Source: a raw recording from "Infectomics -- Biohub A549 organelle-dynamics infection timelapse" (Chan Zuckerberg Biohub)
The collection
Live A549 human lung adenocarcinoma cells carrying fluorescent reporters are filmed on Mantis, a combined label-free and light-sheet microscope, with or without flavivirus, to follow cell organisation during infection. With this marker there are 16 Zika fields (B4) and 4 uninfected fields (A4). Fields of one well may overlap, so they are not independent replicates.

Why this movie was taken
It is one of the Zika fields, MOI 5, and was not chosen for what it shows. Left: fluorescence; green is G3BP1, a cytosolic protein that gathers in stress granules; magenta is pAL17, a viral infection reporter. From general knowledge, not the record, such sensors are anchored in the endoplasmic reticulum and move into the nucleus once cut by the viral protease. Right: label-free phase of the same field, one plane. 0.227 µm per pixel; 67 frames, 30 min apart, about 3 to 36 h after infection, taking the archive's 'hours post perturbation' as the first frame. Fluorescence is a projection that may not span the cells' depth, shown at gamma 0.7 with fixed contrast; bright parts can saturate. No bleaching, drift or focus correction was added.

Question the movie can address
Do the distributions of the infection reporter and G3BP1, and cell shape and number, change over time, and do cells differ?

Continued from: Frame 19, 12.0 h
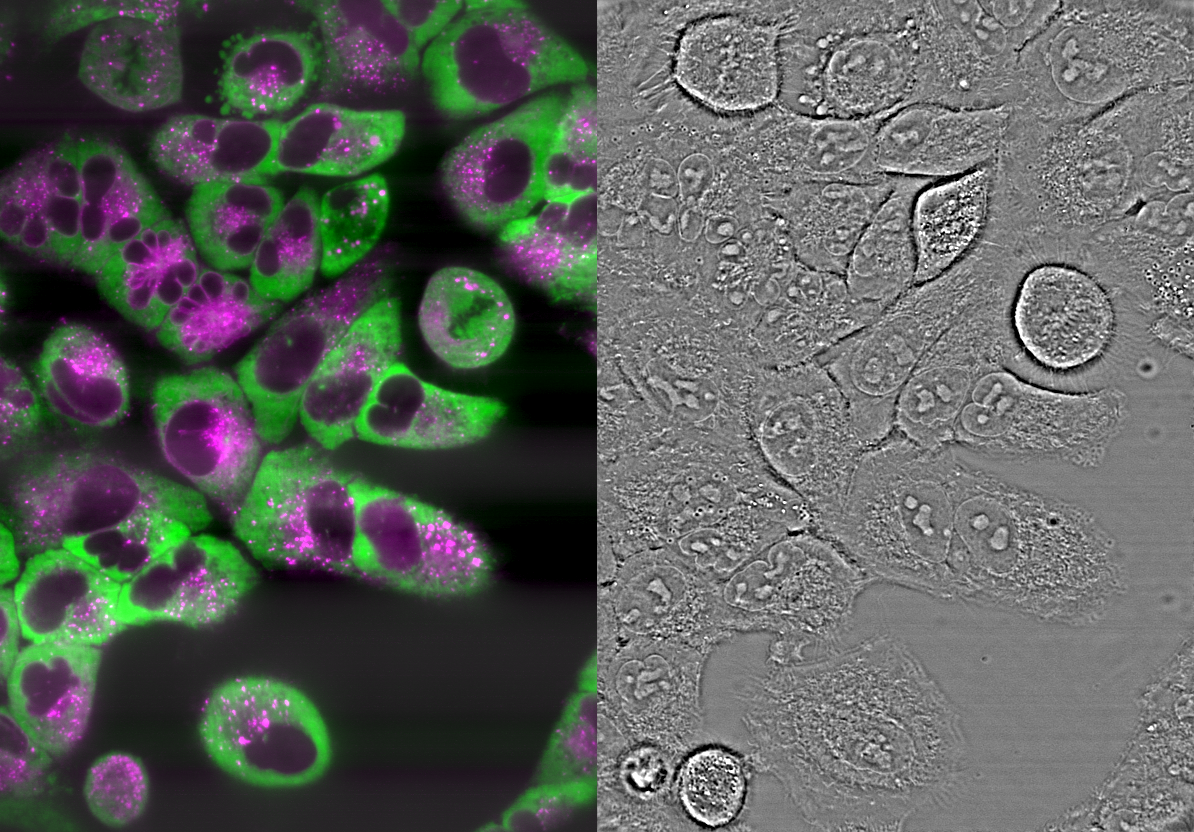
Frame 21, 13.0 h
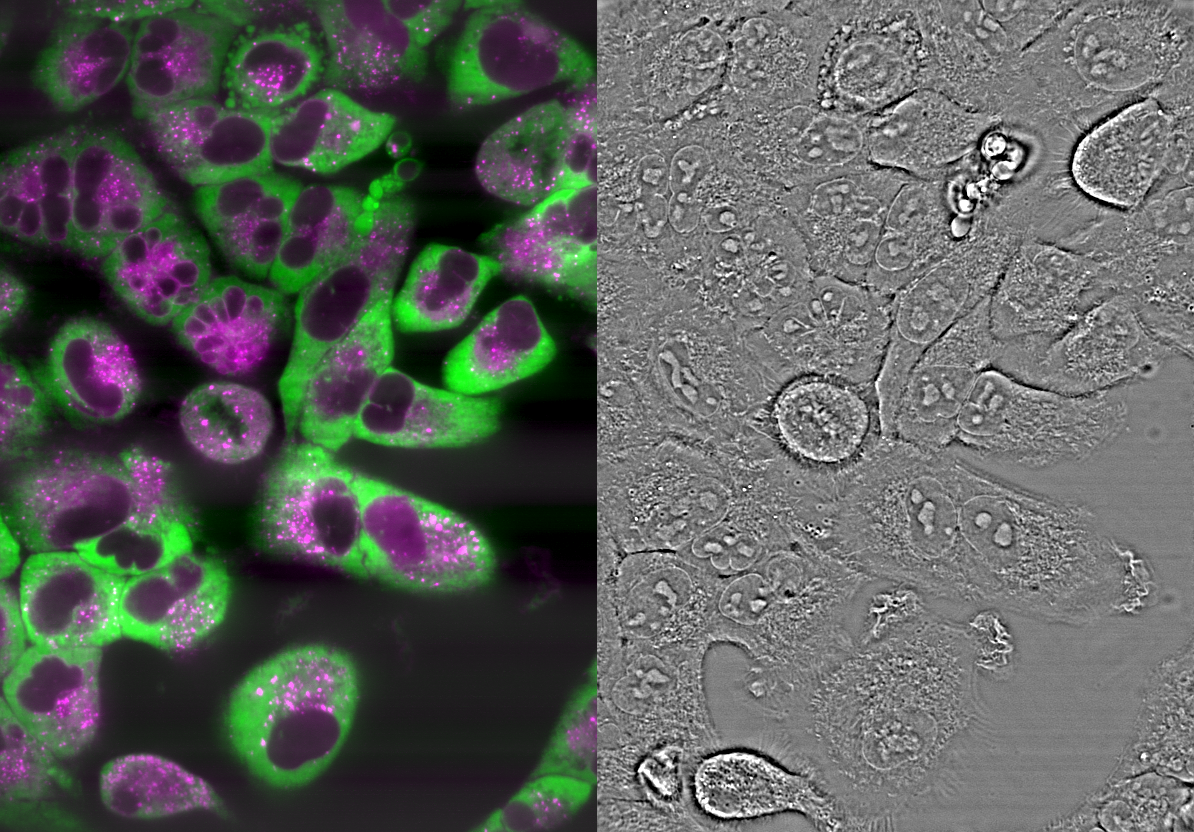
The sheet keeps dividing while one cell dies. The large cell facing the open area separates its chromosomes, becoming two cells by 12.5 h, each with a bar excluding G3BP1; by 13.0 h both flatten around re-formed nuclei. The upper-left cell divides in parallel. Two more enter mitosis: the central-left cell rounds with a chromosome-like zone excluding G3BP1, and the upper-right cell rounds as its nuclear boundary disappears. In both, reporter pushed into the nucleus at 12.5 h, supporting prophase folding as one source of these streaks.

The compact cell breaks into G3BP1-filled blebs by 12.5 h, then a chain of separate bodies, probably apoptosis. It looked abnormal from the start, so a Zika cause is unproven. The formerly triangular cell re-extends into a teardrop, undivided.

The filling nucleus in the open-edge pair brightens by about a third within this hour and now exceeds the reporter in its own cytoplasm, while its partner's stays dark. An even rise confined to one nucleus is what protease release should give, so cleavage is now the likeliest reading, though still only in one cell. G3BP1 forms no convincing stress granules.

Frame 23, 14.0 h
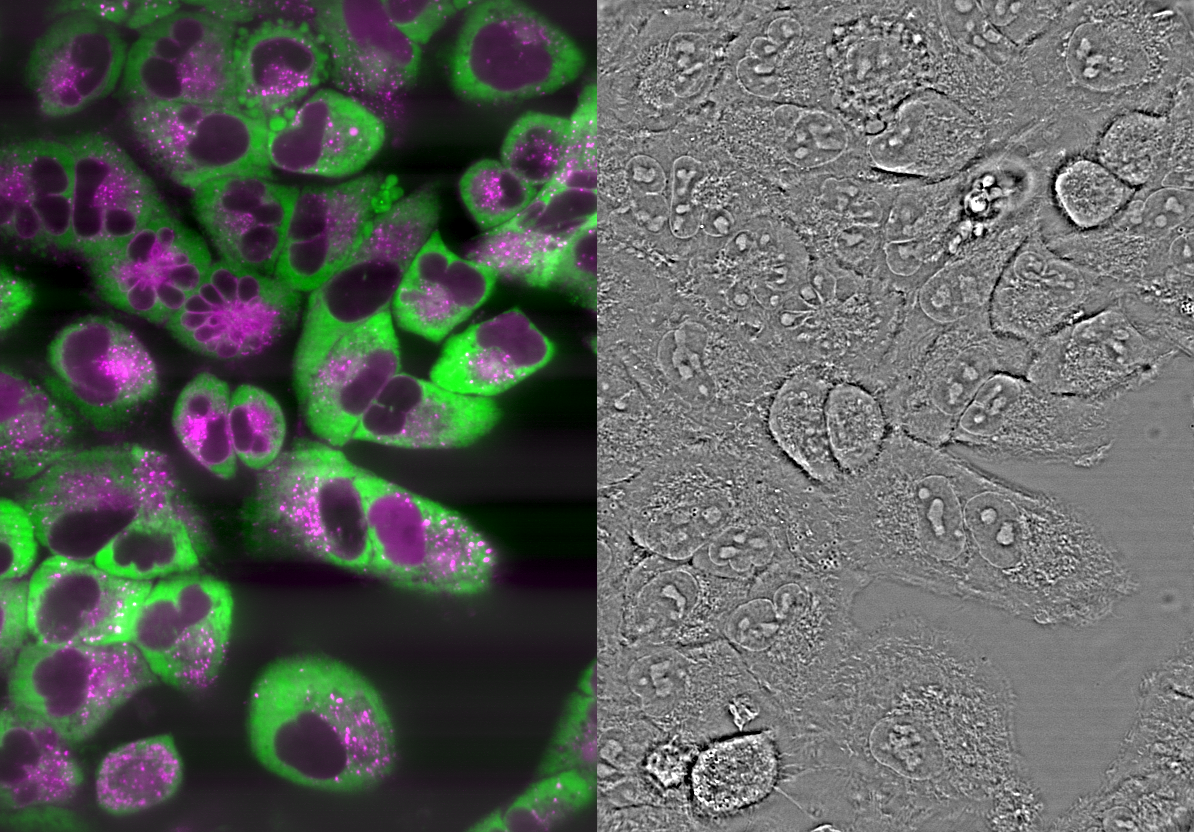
Both mitotic cells complete division, so host proliferation continues alongside the still-limited infection readout. The central-left cell is already two bodies at 13.5 h, one blebbing heavily with dim G3BP1. By 14.0 h both daughters have smooth outlines, G3BP1 and re-formed nuclei. Such blebs probably vent cortical pressure during cytokinesis, so blebbing with brief G3BP1 loss need not mean death. Reporter clusters press into both new nuclei, and one daughter has a separate small G3BP1-free lobe, adding support for lobing at mitotic exit, though a micronucleus is possible. The upper-right cell also becomes two.

The compact cell's remnants keep shrinking, consistent with its probable apoptosis. The teardrop cell pulls in its tail without dividing, while the isolated cell flattens into a broad lamella.

The reporter-filled nucleus at the open edge keeps rising, to roughly one and a half times its level at 12 h, while its neighbour stays dark. A sustained rise in one nucleus strengthens the case for released reporter. G3BP1 stays diffuse, with no convincing stress granules.

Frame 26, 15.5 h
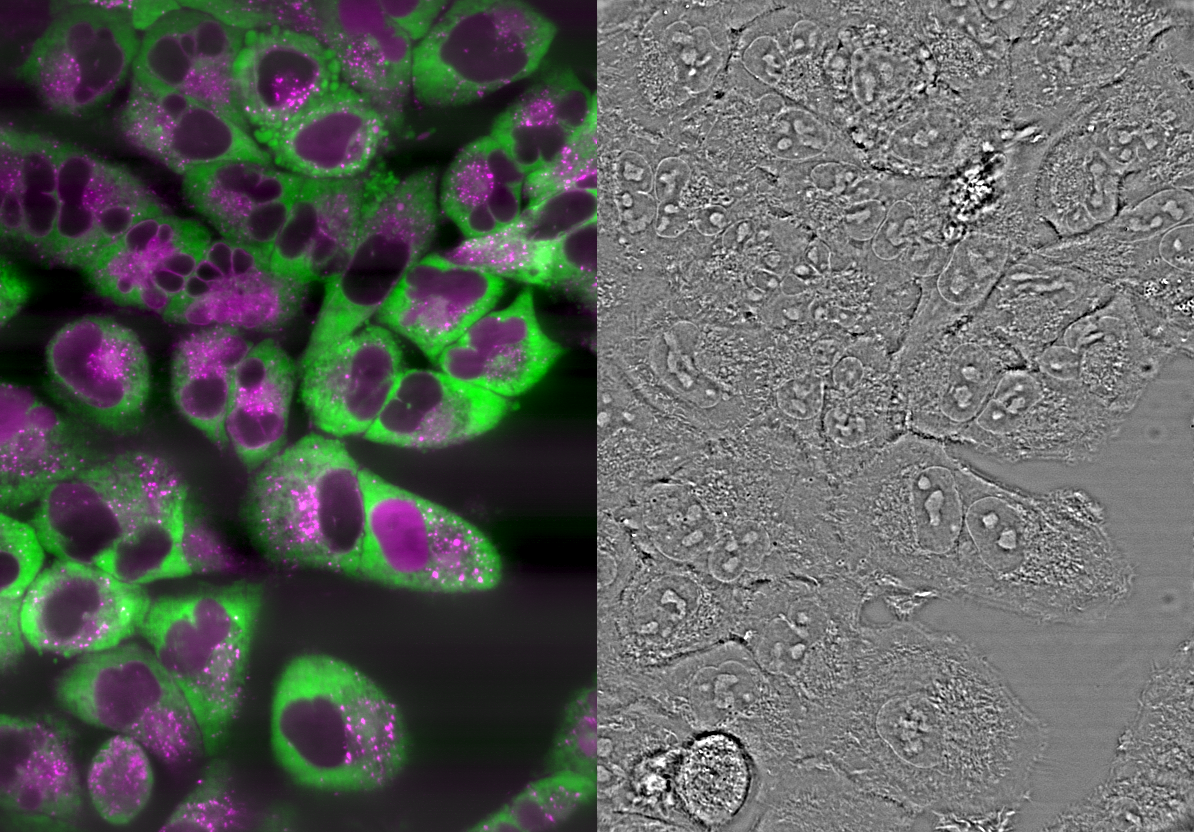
The clearest infection-related change is that reporter release is no longer confined to one cell. The filled open-edge nucleus reaches about twice its 10 h level and twice the signal of its own cytoplasm, while its neighbour's stays dark; it keeps normal-looking nucleoli and diffuse G3BP1. One daughter of the large cell that divided at 12.5 h now follows: its nuclear reporter only matched its cytoplasm at 14.0 h but is about three times higher by 15.5 h. Even, cell-by-cell rises like these fit protease release. A few other nuclei, at the left and upper edges and lower left, also carry diffuse reporter, but I cannot call a sustained rise there.

The central-left daughters spread from 14.5 h with their nuclei split into separate G3BP1-free lobes around reporter clusters. Phase shows nucleoli in these lobes, so lobing at mitotic exit persists into interphase, probably because envelopes re-form around scattered chromosome groups or trapped membrane. The upper-right daughters also flatten, at least one with a lobed nucleus.

The compact cell's remains collapse into granular debris, as expected after death. The former teardrop cell rounds without dividing, and the upper-edge cell keeps blebbing. No convincing stress granules form.

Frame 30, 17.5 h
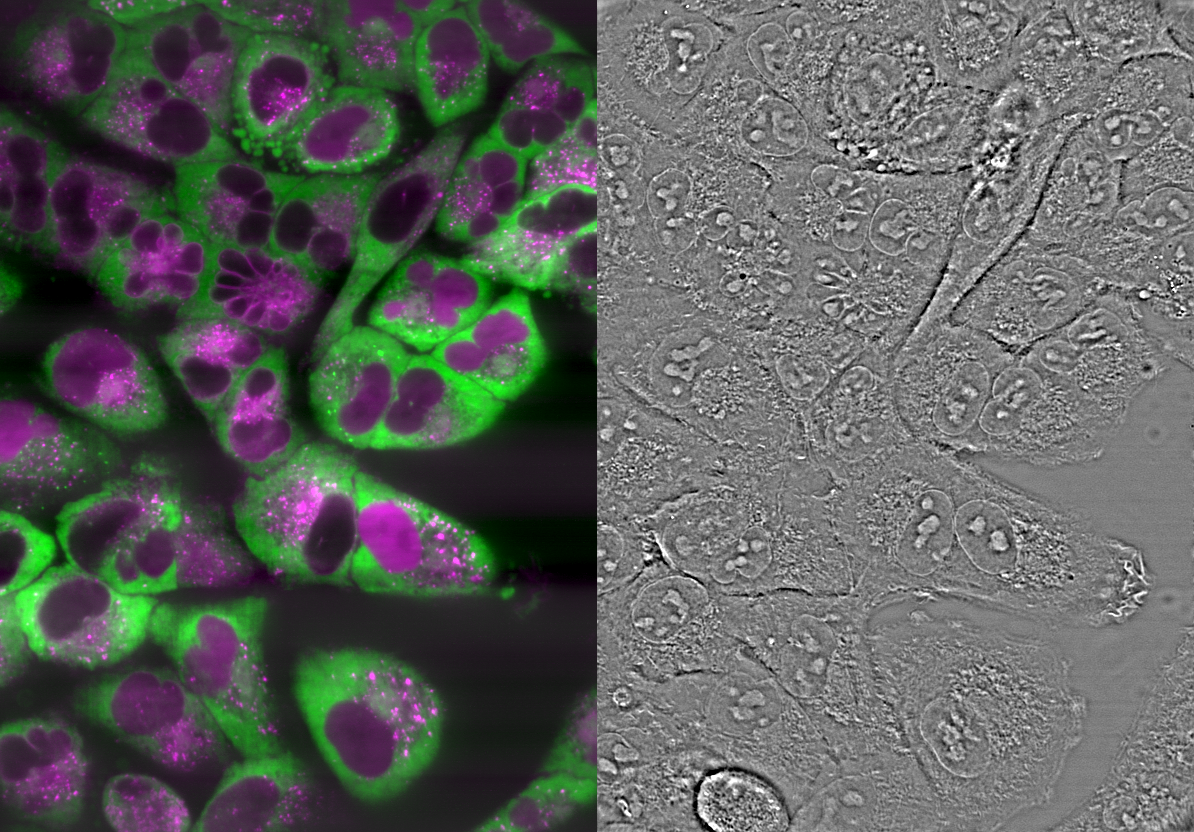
Reporter is now entering several nuclei, which suggests viral protease activity is becoming detectable in more cells. The left-side cell's kidney-shaped nucleus, the isolated cell's nucleus, both daughters of the large cell that divided at 12.5 h and the undivided high-G3BP1 pair beside them gain diffuse signal, clearest from 16.5 to 17.5 h. The lobed nucleus of one daughter from the 5 h division, at lower left, also fills. The open-edge nucleus stays bright while its immediate neighbour remains dark, so a field-wide brightness change is unlikely. These graded, staggered rises fit cells reaching cleavage at different times, though this is not independent proof of infection.

One cell of the undivided high-G3BP1 pair shows discrete cytoplasmic G3BP1 puncta at 17.0 h, with fewer at 17.5 h. These are the first plausible stress granules, but both cells of the pair carried small surface blebs at 16.0 to 16.5 h, and blebs projected over the cell could look similar.

Division continues: an upper-edge cell rounds at 16.0 h, blebs with dim G3BP1 at 16.5 h and is two flattening daughters by 17.0 h. The former teardrop cell remains round and undivided.

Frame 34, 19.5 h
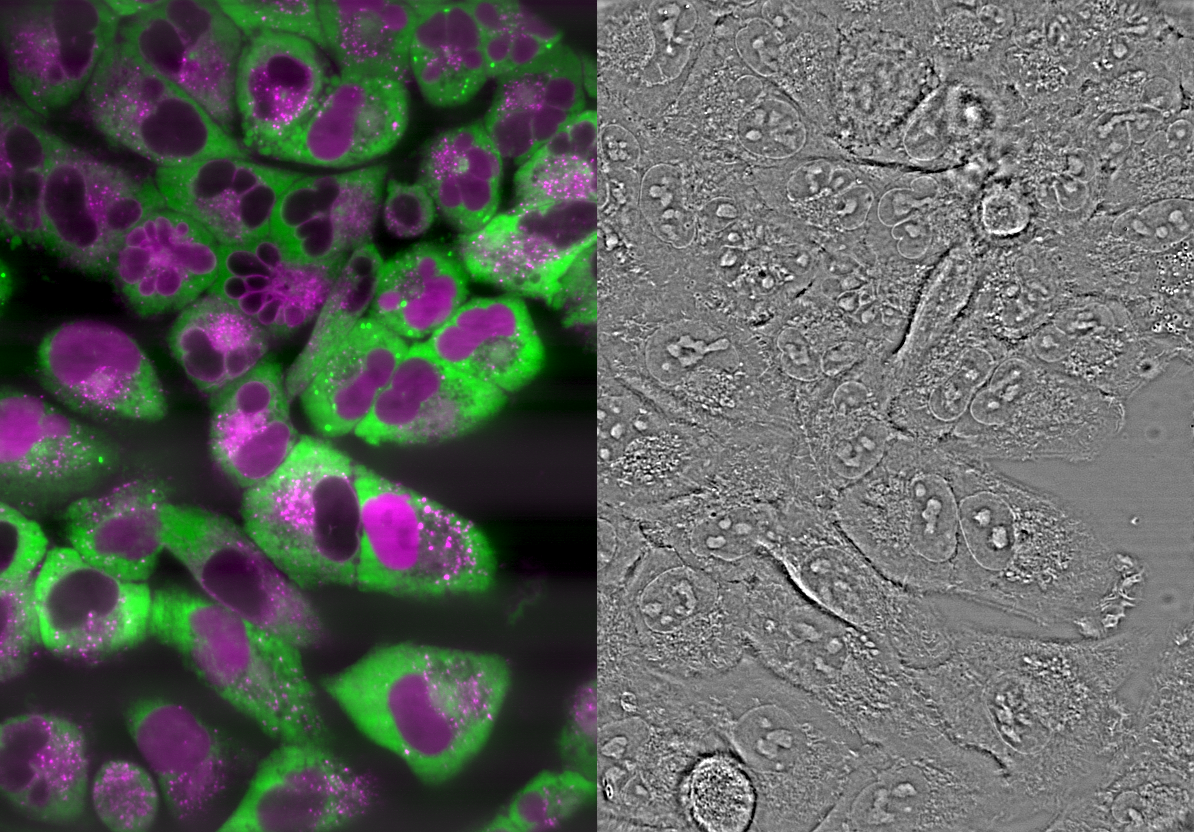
The split between cells that have cleaved the reporter and cells that have not widens, as expected if viral protease builds up at different times. Reporter rises further in the open-edge nucleus, while its immediate neighbour's stays dark. The high-G3BP1 daughters, their neighbours and the left-side cell also gain even nuclear signal. One of the two cells with fan-shaped nuclear lobes now has reporter-filled lobes, whereas the other's stay mostly dark, so lobing alone does not explain entry.

The spindle-shaped cell near the upper edge rounds by 18.5 h on a thin tail and is two cells by 19.0 h. One daughter stretches along the old process while the other stays round, and both exclude G3BP1 from re-formed nuclei by 19.5 h.

At lower left, two overlapping cells appear to slide past each other, separating a dark nucleus from a reporter-containing one.

G3BP1 shows only a few isolated bright dots amid diffuse signal, so a broad stress-granule response is still absent.

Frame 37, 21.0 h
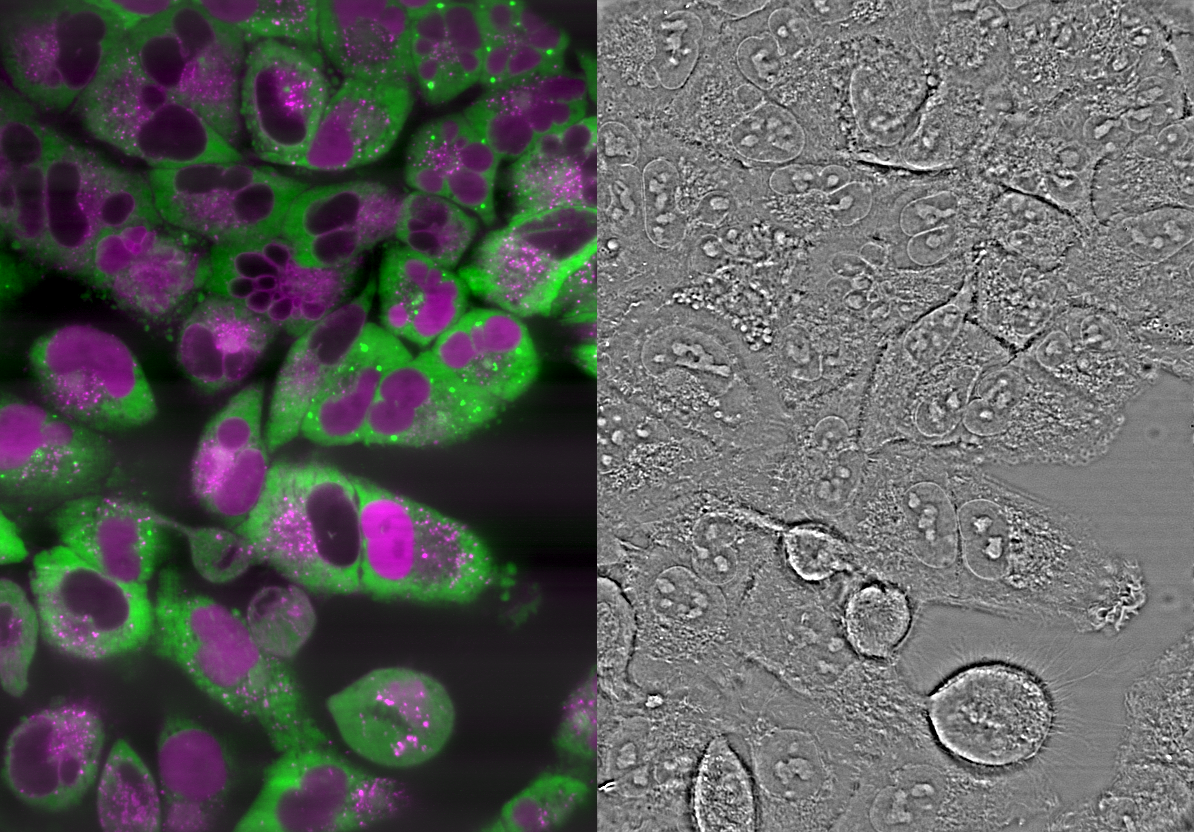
Cells with contrasting reporter states both enter mitosis, so protease-like reporter release does not by itself prevent mitotic entry. The reporter-filled isolated cell loses most nuclear signal by 20.5 h, then rounds on retraction fibres by 21.0 h, with G3BP1 spreading through it except for a plate-like zone. Its reporter probably dispersed as the nuclear envelope broke down, rather than cleavage reversing. The lower-left dark-nucleus cell rounds at 20.5 h and is two bodies by 21.0 h, each with a zone excluding G3BP1.

Cytoplasmic G3BP1 puncta become more numerous in the reporter-positive high-G3BP1 daughters and a neighbour. Their persistence at 20.5 and 21.0 h strengthens the stress-granule interpretation, although aggregates remain possible. Another reporter-positive cell shows puncta at 20.5 h that largely disappear by 21.0 h.

The fan-shaped nucleus with reporter-filled lobes loses its ordered outline from 20.5 h, while reporter becomes hazier and phase shows many round vesicle-like bodies. This suggests cell injury, perhaps infection-related; the darker fan remains intact.

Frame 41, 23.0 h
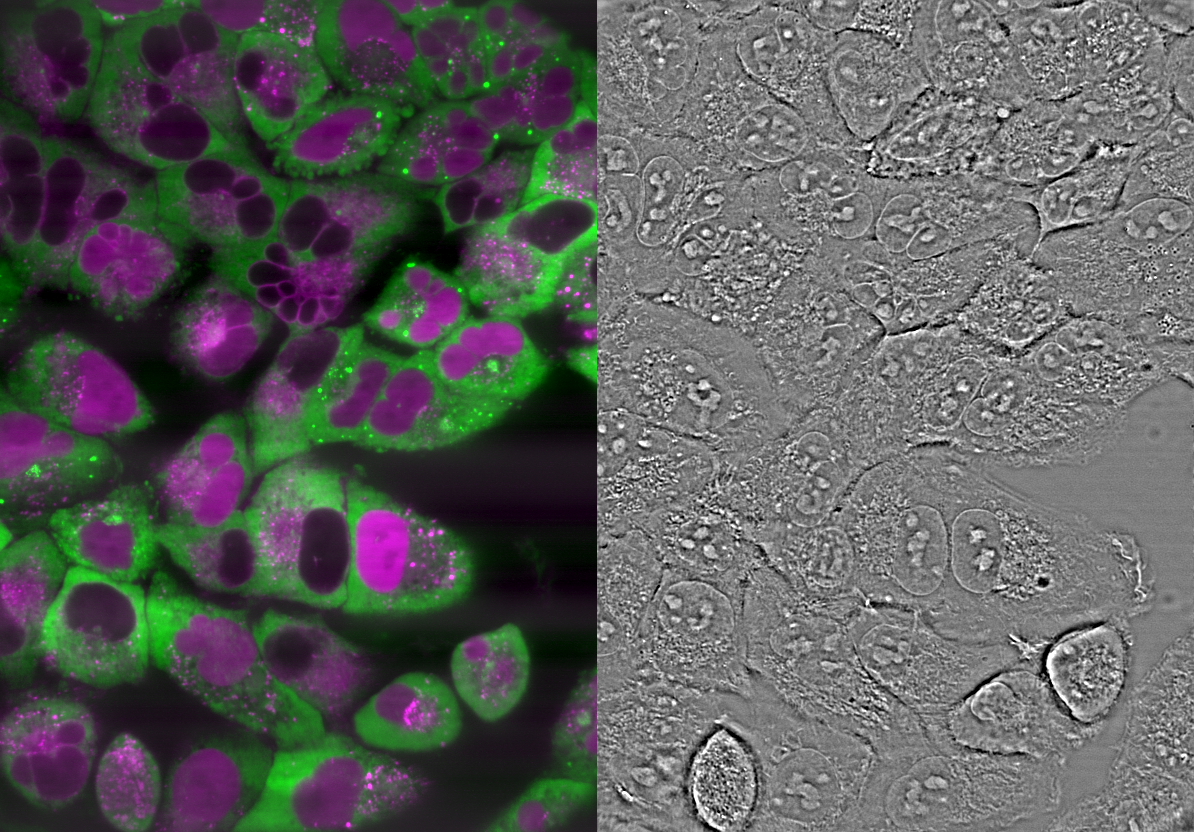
The reporter states survive mitosis. The reporter-positive isolated cell becomes two by 22.0 h, and by 23.0 h reporter has refilled a re-formed nucleus in one daughter and a small nuclear lobe in the other. This supports dispersal at envelope breakdown, then re-import of already freed reporter. The dark-nucleus cell's two daughters instead flatten with nuclei that still exclude reporter, so mitotic mixing alone does not fill a nucleus.

A small cell beside the left-side cell gains nuclear reporter in formerly dark lobes, probably newly detectable cleavage. In the open-edge pair, one nucleus stays bright and the other dark.

G3BP1 puncta persist in the high-G3BP1 daughters and appear in reporter-positive cells at left, while the open-edge dark cell stays smooth. This favours infection-linked stress granules in some cells, though aggregates remain possible.

The damaged-looking fan regains a lobed outline and shows fewer vesicles, so I called injury too readily. A reporter-positive upper-edge cell is blebbing at 23.0 h.

